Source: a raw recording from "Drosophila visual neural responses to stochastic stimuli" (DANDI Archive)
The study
The authors image neurons of the motion-detection circuit in the optic lobe of living fruit flies by two-photon microscopy during visual stimulation. They alter ion channel expression in single cell types to ask how the timing of excitatory and inhibitory inputs sets the speed tuning of the direction-selective T4 (light-edge) and T5 (dark-edge) cells.

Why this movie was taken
It is one recording of many, from a female control fly (Mi1_ArcLD, no manipulation listed); the collection also has flies expressing the sodium channel NaChBac in Mi1. Mi1 neurons, excitatory medulla inputs to T4, carry the voltage indicator ArcLight, which dims slightly on depolarisation. One grey panel: fluorescence (930 nm excitation). The clip covers 0 to 59.69 s: 195 frames, about 0.31 s apart, each averaging 4 raw frames (3991-4770 of 8498). Times assume 13 Hz; the series header says 3 Hz, taken to be an error. What stimulus was shown, and when, is not stored. Averaging hides fast changes, and voltage signals may be too small to see. Stripes or uniform flicker are probably stray stimulus light. Frames appear already motion-corrected, which can leave black margins and jumps; 1 px smoothing, fixed contrast, no stated bleaching correction. Scale not recorded; orientation may be rotated or mirrored. The clip was not chosen for its content.

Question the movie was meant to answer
Does ArcLight fluorescence in control Mi1 neurons change over time during a visual-stimulus session, and if so where and how fast?

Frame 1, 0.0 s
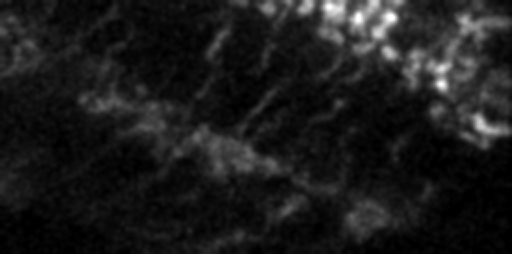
Mi1 neurons carry the ON signal through the fly's medulla, one per visual column. In other work, light makes photoreceptors inhibit L1, which then releases less inhibitory glutamate onto Mi1, and GABAergic inhibition also shapes the response (PMC6845231). Mi1 therefore depolarises at a light increment and releases acetylcholine onto T4 dendrites in layer M10. T4 compares this excitation with differently timed inputs, so the duration of the Mi1 response helps set which speeds T4 prefers. This control fly should show the unmanipulated voltage response, against which NaChBac-expressing Mi1 can be judged.

ArcLight sits in the membrane and outlines the cells' architecture here. Thin, roughly parallel processes, probably Mi1 neurites following the columns, cross dark neuropil between bright arbor clusters and a dimmer band where many arbors merge. Fainter fibres continue beyond the band toward a third, diffuse strip of membrane. Mi1 has arbors in M1, M5 and M9/10 (PMC6845231), and other control flies in this dataset show the same bright cluster, middle band and faint third layer, so the band is probably M5. Orientation is not recorded, so the clusters could be M1 or M9/10. The ring-like profile near the band's end may be a cell body or a column-sized arbor cut across; similar rings lie within the band in other control flies.

The clip opens mid-recording, so the cells may already be adapted to stimulation. Brightness in one frame mainly reflects the amount of labelled membrane and indicator expression, so the bright clusters need not be more hyperpolarised than the band. This frame provides only the baseline for later dimming or brightening.

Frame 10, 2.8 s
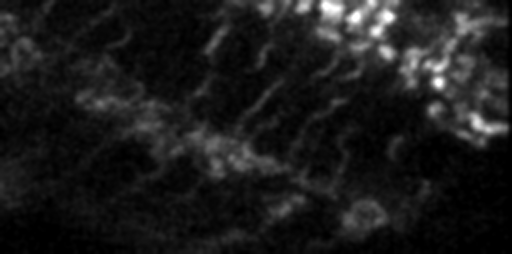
The Mi1 neurons show no dimming that would suggest depolarisation over these 2.8 s. The clusters brighten instead: those around the curved arbor are about 8% brighter at 2.8 s than at 0 s, the other clusters about 3% and the band about 4%. Hyperpolarisation would brighten ArcLight too, but the whole tissue also jumps sideways at 2.8 s, by less than a quarter of a neurite's width. The brain therefore probably moved and changed how much labelled membrane lay in the imaged plane. Brief responses could be blunted because each frame averages 0.31 s.

The neurites between clusters and band, and the fibres beyond the band, are already present at the start. They look more or less continuous from frame to frame only to about the extent that photon noise produces, so they give no sign of growth.

The round profile near the band's end keeps a centre dimmer than its rim. It could be a cell body with an unlabelled nucleus, but Mi1 somata normally lie in the distal medulla cortex, so a column's arbor cut across is at least as plausible.

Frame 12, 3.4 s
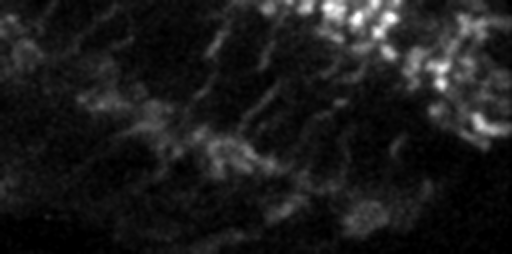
The brain swings back by 3.4 s, and the Mi1 membranes lose the brightness they had gained. The clusters fall by about 4–7% from 2.8 to 3.4 s as the tissue reverses its sideways jump, while the band hardly changes. The same membranes brightened on the way out and dim on the way back, so displacement explains the change better than depolarisation. Neighbours also change in opposite ways: among the clusters, the lower of two touching bright spots drops by about 11% while the upper one gains about 5%. One shared depolarisation would dim both. Contractions of muscle or gut could tug the brain this way, though neither is visible here.

Neurites look shorter or longer in single frames, but by little more than photon noise, and remodelling within 0.6 s is unlikely. The round profile's mottled centre at 3.4 s is also within that noise, so it does not show that the plane has moved toward the top of a cell body.

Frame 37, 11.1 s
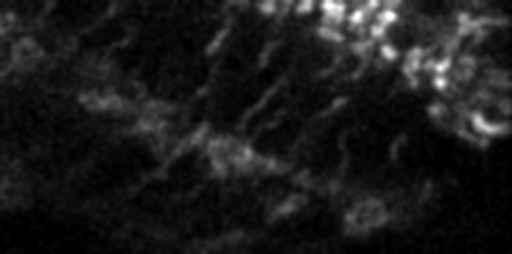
The Mi1 clusters flicker rhythmically, about once every 1.2 s, and the brain sways with the same rhythm. The clusters around the curved arbor rise and fall by about 2% around their mean, in step with a displacement far smaller than a neurite's width. Adjacent membranes change in opposite directions, as expected when structures slide past the imaged plane. A small rhythmic voltage signal cannot be excluded, but one shared depolarisation would dim neighbours together. The driver could be muscle or gut, or a faster rhythm sampled too slowly to resolve.

There is no lasting dimming of the clusters or band, so neither sustained depolarisation nor strong bleaching is evident; brief responses could still be averaged away.

One process runs through the band and out the far side, roughly in line with the column-like neurites, and is present throughout this interval. Mi1 axons normally end in M9–M10, so this supports the band as an intermediate arbor layer such as M5, unless the process belongs to another labelled cell. The round profile keeps a centre roughly a quarter dimmer than its rim, with no repeated filling beyond photon noise.

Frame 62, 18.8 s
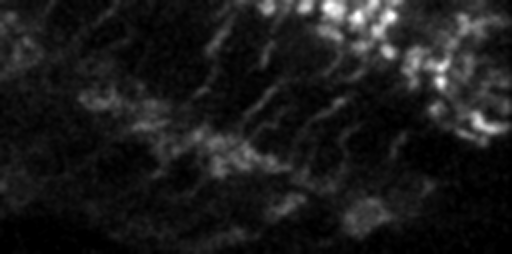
The Mi1 neurons show no sustained voltage change from 11.1 to 18.8 s. The clusters end within about 1% of their starting level and the band within about 2%, no more than the usual variation between single frames. In other work, Mi1 calcium keeps a plateau during 5 s light flashes (PMC6845231), so a long bright step might have left a lasting ArcLight dimming; none appears, but the stimulus here is unknown. ArcLight itself follows voltage within tens of milliseconds (PMC3842285), so averaging over 0.31 s is what would hide brief signals. A flat average can therefore come from active cells as well as quiet ones.

The brain keeps swaying slightly, at close to one cycle every 1.2 s, but less than a neurite's width.

The process crossing the band stays visible on its far side at much the same strength through the interval, and the round body keeps its dim centre. The process is therefore a lasting fibre, although its junction with the Mi1 neurites is hidden among the band's arbors, so it may belong to another cell.

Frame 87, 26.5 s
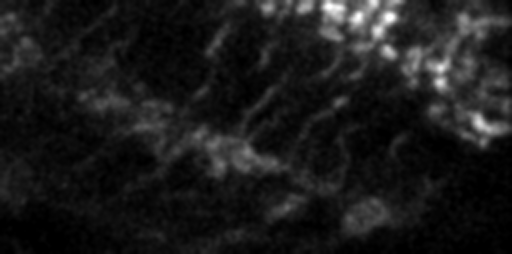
The Mi1 neurons again show no sustained voltage change, but one spot among the clusters varies alone. The lower of the two touching bright spots dims by about 10% at 22.8 s, is back near its mean at 25.2 s and dims by about 9% at 26.5 s, while the upper spot stays within about 2%. These dips are larger than photon noise in such a small spot. A local depolarisation of one column's arbor would look like this, yet so would a slight displacement of a small, bright structure, and the brain continues to sway slightly. Without stimulus times the two cannot be separated.

The clusters and band are only about 3% lower at 26.5 s than at 18.8 s, close to the variation between single frames, so there is little sign of bleaching. Brief responses could still be averaged away.

At least two faint processes leave the band on the side away from the clusters throughout, roughly in line with the column-like neurites. They could be axons passing an intermediate layer such as M5, or fibres of other labelled cells.

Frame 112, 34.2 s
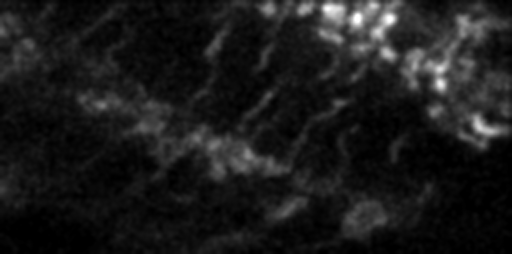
The Mi1 neurons again show no sustained voltage response; the clusters and band keep their average level from 26.5 to 34.2 s. Among the clusters, the two touching spots trade places. The lower one, dim at 26.5 s, is about 4% above its mean by 27.7 s, just as the upper one falls to about 11% below its own. Two columns with different inputs could differ this way, but a slight displacement that favours one spot over its neighbour is at least as likely. Strong bleaching is still not apparent.

The brain's movement becomes larger and less regular after about 31 s: the tissue jumps along the columns at 31.7 s, sideways at 32.6–32.9 s and along the columns again at 33.8–34.2 s, each time by a fraction of a neurite's width. The neurites keep their places. Those from the cluster side run down to the band, and fainter fibres continue from its far side, so column-like neurites probably feed its arbors. The join is hidden among the arbors, so a near and a far process cannot yet be called one Mi1 axon.

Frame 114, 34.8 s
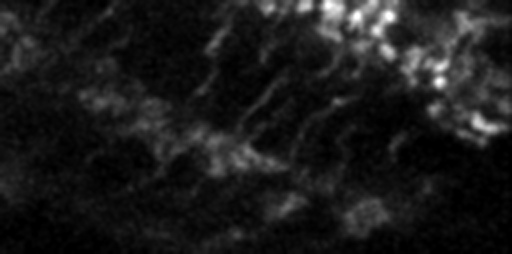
The Mi1 arbors in the band become about 7% fainter from 34.2 to 34.8 s, while the clusters do not dim. Depolarisation confined to the band's arbors would dim ArcLight like this. However, the band starts unusually bright, about 4% above its mean, and ends about 3% below it, and its single frames vary by about 2% in any case. The brain also slides along the columns over the same 0.6 s, by little more than a tenth of a neurite's width. A passing displacement and photon noise are therefore enough to explain the change, and it does not count as a response.

The neurites between clusters and band, and the membrane around the curved arbor, stay in place. Single frames show small gaps and closures, but they are mostly within photon noise and show neither growth nor a shared synaptic input.

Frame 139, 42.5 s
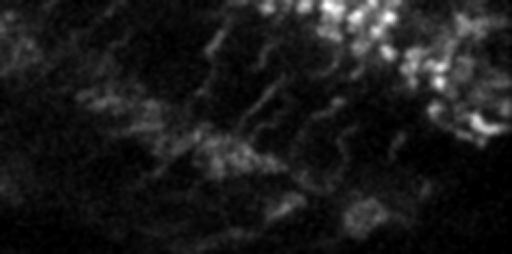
The Mi1 neurons briefly dim together at 36.6–36.9 s: the clusters fall to about 6% below their mean, the band about 4% and the neurites about 3%, and the dip is over within a second. A shared depolarisation would look like this. Yet the dip is no deeper than the largest one expected by chance in so many frames, it is not repeated clearly, and the tissue jumps sideways immediately afterwards, at 37.2–37.5 s. It remains at most a candidate response, without a stimulus time to test it.

Otherwise the cells show no sustained voltage change. The clusters average about 1–2% lower than earlier while the band hardly changes, too little to separate depolarisation from bleaching or movement.

The wavy neurite near the round body leads down to faint membrane that continues from the band's tapering end, and both are present throughout. The arbor layer therefore probably extends into further columns, and its apparent end may only be where the plane leaves it. Fibres on the band's far side also remain, consistent with an intermediate layer.

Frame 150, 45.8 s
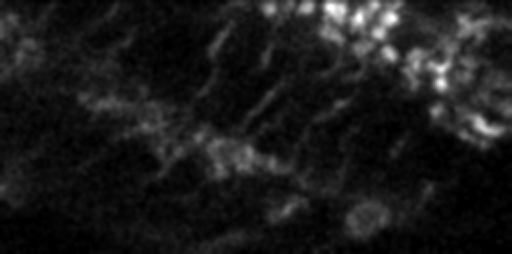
The Mi1 neurons again show no sustained voltage response. The clusters stay within about 3% of their mean from 42.5 to 45.8 s, and the band varies by a few percent without settling lower. That argues against prolonged depolarisation or rapid bleaching, but not against brief responses lost in averaging.

The brain lurches sideways in one direction at 44.3 s and in the other at 45.8 s, each time by a fraction of a neurite's width. Neurites stay in place, apart from gaps in single frames that are mostly photon noise, so nothing suggests a change in cell shape. The wavy neurite still runs down to the faint membrane beyond the band's tapering end, supporting an arbor layer that continues into further columns.

The round body keeps its dim centre throughout. A fainter round profile among the clusters is ring-like too. Rings of this size recur within the arbor layers of other control flies, so these may be column-sized arbors cut across as easily as cell bodies, and they do not show which side of the tissue is distal.

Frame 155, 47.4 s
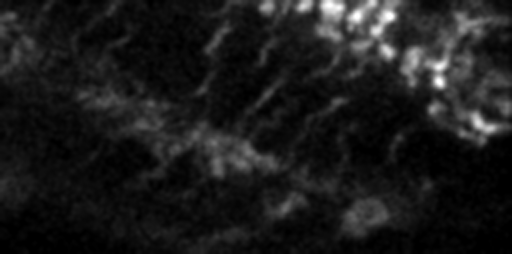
The Mi1 clusters brighten rather than dim from 45.8 to 47.4 s. Those around the curved arbor gain about 7% and the upper of the touching spots about 10%, whereas the band ends within about 1% of its start after a passing dip. Hyperpolarisation would brighten ArcLight, but over the same 1.6 s the tissue swings from one sideways extreme to nearly the other. Movement of membrane relative to the imaged plane is the more likely cause. The band does not share the rise, so a voltage change across all compartments of Mi1 is unlikely.

The column-like neurites and the faint membrane extending the band toward the round body stay in place, again fitting an arbor layer that continues into further columns. Individual neurites seem to bend or break in single frames, but by little more than photon noise, and the round body's centre does not fill beyond that noise.

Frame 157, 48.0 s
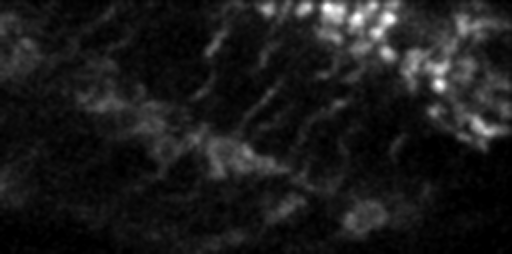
The Mi1 clusters around the curved arbor dim together at 47.7 s, by about 10% from the bright level at 47.4 s. The curved arbor and both touching spots each fall by about 11–12%. By 48.0 s the lower spot has recovered to above its mean, the upper one remains slightly low and the curved arbor is still about 8% below its mean. The other clusters and the band change by only a few percent.

Depolarisation of several neighbouring columns could dim ArcLight this way. However, 47.4 s was unusually bright, recovery is uneven, and the brain is shifting by a fraction of a neurite's width, first sideways and then along the columns by 48.0 s. Without a repeat or a known stimulus time, movement explains the change at least as well.

Neurites look fainter or broken at 47.7 s, but mostly within photon noise. The thin strand from the band's tapering end into the faint membrane beyond it is present throughout, consistent with arbors in further columns.

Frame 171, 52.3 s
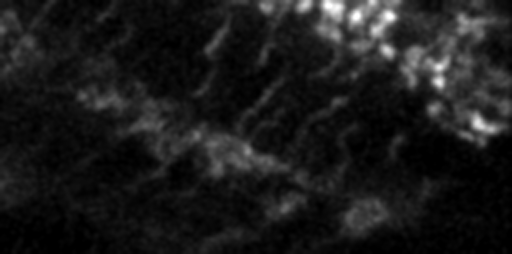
The Mi1 clusters around the curved arbor recover together: by 48.6 s both touching spots are about 7% above their means and the curved arbor about 5%. The upper spot slips to about 4% below its mean at 49.5 s. Such rises and falls follow a brain that is moving more, with a strong sideways reversal at 49.8–50.5 s, so they need no voltage change.

At 51.1 s the band falls about 8% below its mean and the clusters about 2–4%, the clip's lowest shared level. Fast movement during that frame is the likely cause, because fine structure blurs, the dark neuropil brightens as light spreads into it, and at 51.4 s the clusters around the curved arbor overshoot to about 10% above their mean. A depolarisation would dim membranes without blurring them.

The band is back near its mean by 52.3 s, arguing against prolonged depolarisation or rapid bleaching. Fibres on its far side stay visible throughout, so they are real and suit an intermediate layer, but this does not show whether they belong to Mi1. The round body keeps its dim centre.

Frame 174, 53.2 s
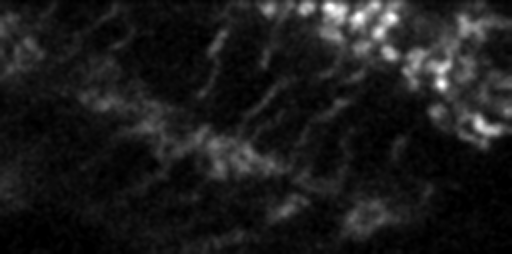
The Mi1 clusters around the curved arbor brighten together at 52.6 s, to about 10% above their mean. The lower touching spot rises to about 12% above its mean, and the upper spot and the curved arbor to about 8%. By 53.2 s all are within about 4% of their means again. This is the sign of hyperpolarisation, not depolarisation. However, the tissue reverses sideways between 52.6 and 53.2 s by about a fifth of a neurite's width, and the band rises by no more than about 4%, so displacement is the likelier cause. A brief hyperpolarisation limited to these arbors cannot be excluded.

The band is within its usual variation at 53.2 s, with no shared dimming. The neurites stay in place, and their apparent gains and losses in single frames are mostly photon noise. The band's tapering end still continues faintly toward the round body, consistent with arbors in further columns.

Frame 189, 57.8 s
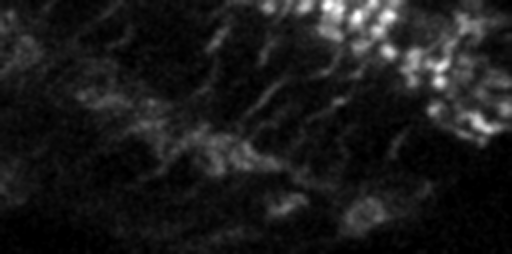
The Mi1 neurons again show no sustained voltage response: clusters and band return repeatedly to their usual levels between 53.2 and 57.8 s. The clearest local change is in the small spot between the touching spots and the curved arbor, which stands about 20% above its mean at 57.8 s. The lower touching spot is then about 4% below its mean, and the upper spot and the curved arbor about 4% above. A shared depolarisation would dim them all. The brain is also swinging sideways several times in these seconds, so the small spot probably moved more fully into the imaged plane, although a local voltage change cannot be ruled out.

The round body keeps its dim centre throughout.

The neurite with the thick, bright segment leads toward the band, and a process leaves the far side roughly in line with it; both are present through the interval. This supports column-like fibres passing through an intermediate arbor layer. The join is hidden among the arbors, so they could belong to different cells.

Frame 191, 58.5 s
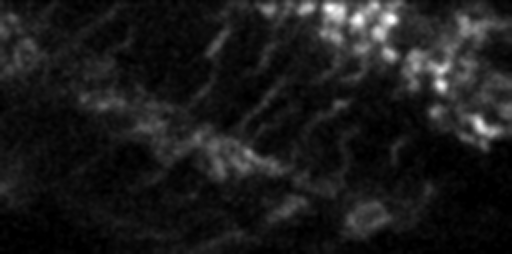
The Mi1 clusters around the curved arbor dim by about 7% from 57.8 to 58.5 s, while the band changes by only about 1% overall. The small spot among them falls steadily, from about 20% above its mean to about 5% below. The upper touching spot rises slightly at 58.2 s and then drops to about 5% below its mean; the lower one recovers at 58.2 s but slips back. The curved arbor ends close to its mean.

A depolarisation of these arbors would dim ArcLight, but the spots do not keep the same time course. By 58.5 s the brain has also slid along the columns by more than in any earlier frame, though still by a fraction of a neurite's width. Displacement is therefore the likelier cause.

The neurites, the far-side fibres and the round body's ring all remain. The wavy neurite still runs to the faint membrane beyond the band's tapering end, supporting an arbor layer that continues into further columns.

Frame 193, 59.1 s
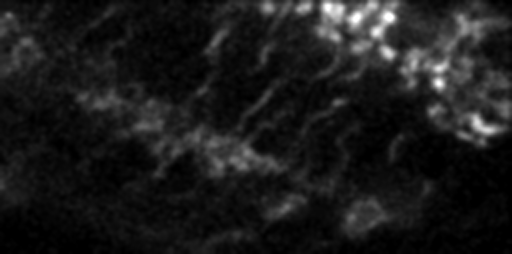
The Mi1 membranes brighten slightly together from 58.5 to 59.1 s: the clusters by about 4–6% and the band by about 5%. Ending a depolarisation would do this, but so would the brain sliding back along the columns from its extreme at 58.5 s, which happens over the same frames. Levels at 58.5 s were only about 1–2% below average, so the rise does not mark recovery from a clear response. Individual spots still differ: the lower touching spot dips to about 7% below its mean at 58.8 s and is back by 59.1 s, while the upper one stays near its mean and then slips about 4% below it.

The column-like neurites continue to link the clusters with the band, and fibres continue on the band's far side. Their apparent breaks in single frames are mostly photon noise, so the intermediate-layer reading stands but Mi1 continuity remains unproven. The round body keeps its dim centre.

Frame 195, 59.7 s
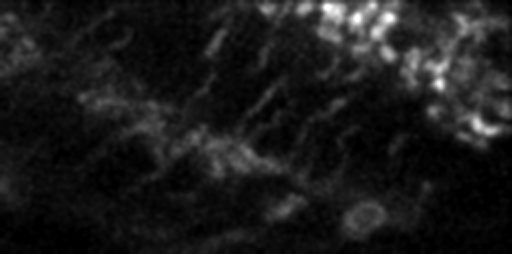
The Mi1 neurons show no clear shared voltage response over these last 0.6 s. The clusters lose about 2–3% and the band about 4%, close to the variation between single frames. The small spot among the clusters dims by about 10%, while the touching spots and the curved arbor change by only a few percent. The brain is nearly still, but such small, uneven changes do not identify depolarisation.

The neurites, the rings and the fibres on the band's far side remain in place. Lasting fibres beyond the band favour an intermediate layer, though not proven Mi1 continuity.

Across this minute the control cells show neither sustained depolarisation nor marked bleaching: 10 s averages of the clusters stay within about 2% of their mean and of the band within about 1%. The faint membrane beyond the band's tapering end is about 13% weaker in the last 10 s than in the first, while the clusters are not, so the plane has probably drifted slightly there. Responses of a few percent lasting a second or less remain untested without stimulus times and finer sampling.

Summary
Mi1 neurons carry the ON signal through each medulla column. In other work, a light increment relieves inhibition from L1, and Mi1 depolarises and excites T4 dendrites in M10. The duration of that response helps set T4's speed tuning. Depolarisation should dim ArcLight in the Mi1 membrane.

Here, column-like neurites run between bright arbor clusters and a dimmer band of merged arbors, and fainter fibres continue beyond the band toward a diffuse third layer. Mi1 has arbors in M1, M5 and M9/10 (PMC6845231), and other control flies show the same arrangement, so the band is probably M5; which end is distal stays open. Averaged over 10 s, the clusters stay within about 2% of their mean and the band within about 1% from 0 to 59.7 s, so the cells show no sustained voltage change and little bleaching.

The clusters do fluctuate. They flicker by about 2% with a rhythm of about 1.2 s, in step with a slight swaying of the brain, and the movement becomes larger and less regular after about 31 s. Changes of around 10% in cluster spots lasting a frame or two (22.8, 27.7, 47.7, 52.6 s) often come with such movement. The neurites, far-side fibres and rings persist throughout; their apparent breaks and fillings in single frames are mostly photon noise.

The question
The movie answers this partly. On the scale of seconds to a minute, ArcLight in these control Mi1 neurons shows no clear shared change. Single frames vary by about 2–3% in the clusters and 2% in the band. The fastest changes take 0.3–0.6 s and are strongest in the clusters around the curved arbor; the rhythmic part follows brain movement and goes in opposite directions in adjacent membranes, so it cannot be assigned to voltage. Two dips are shared by clusters, band and neurites: at 36.6 s (about 3–7%, without blur) and at 51.1 s (band about 8%, with blur, so probably movement). Neither exceeds what chance allows in 195 frames. A 5% dimming lasting a second would stand only about three standard deviations out, so smaller or briefer responses remain untested. They would need unaveraged frames, stimulus times and traces measured per arbor. Silence cannot be concluded.

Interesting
First, lasting fibres leave the band on its far side, roughly in line with neurites on its cluster side. They could be Mi1 axons passing through M5, or fibres of other labelled cells. I am confident that the fibres are real, moderately confident that the band is M5, and less so that each fibre is Mi1. A z-stack with a layer marker and sparse labelling would test this.

Second, the round body keeps a centre about a quarter dimmer than its rim throughout. It could be a soma with an unlabelled nucleus or a column-sized arbor cut across. Similar rings lie within the band in other control flies, and Mi1 somata normally lie in the cortex, so I slightly favour an arbor. A nuclear marker and tracing its neurite would decide.

Third, the sway of about 1.2 s sets a limit on reading voltage from the clusters. Muscle, gut or a faster rhythm sampled too slowly could drive it. The timing depends on the stated 13 Hz rate. Unaveraged frames and a voltage-insensitive red membrane marker would separate it from a stimulus-locked ArcLight signal.

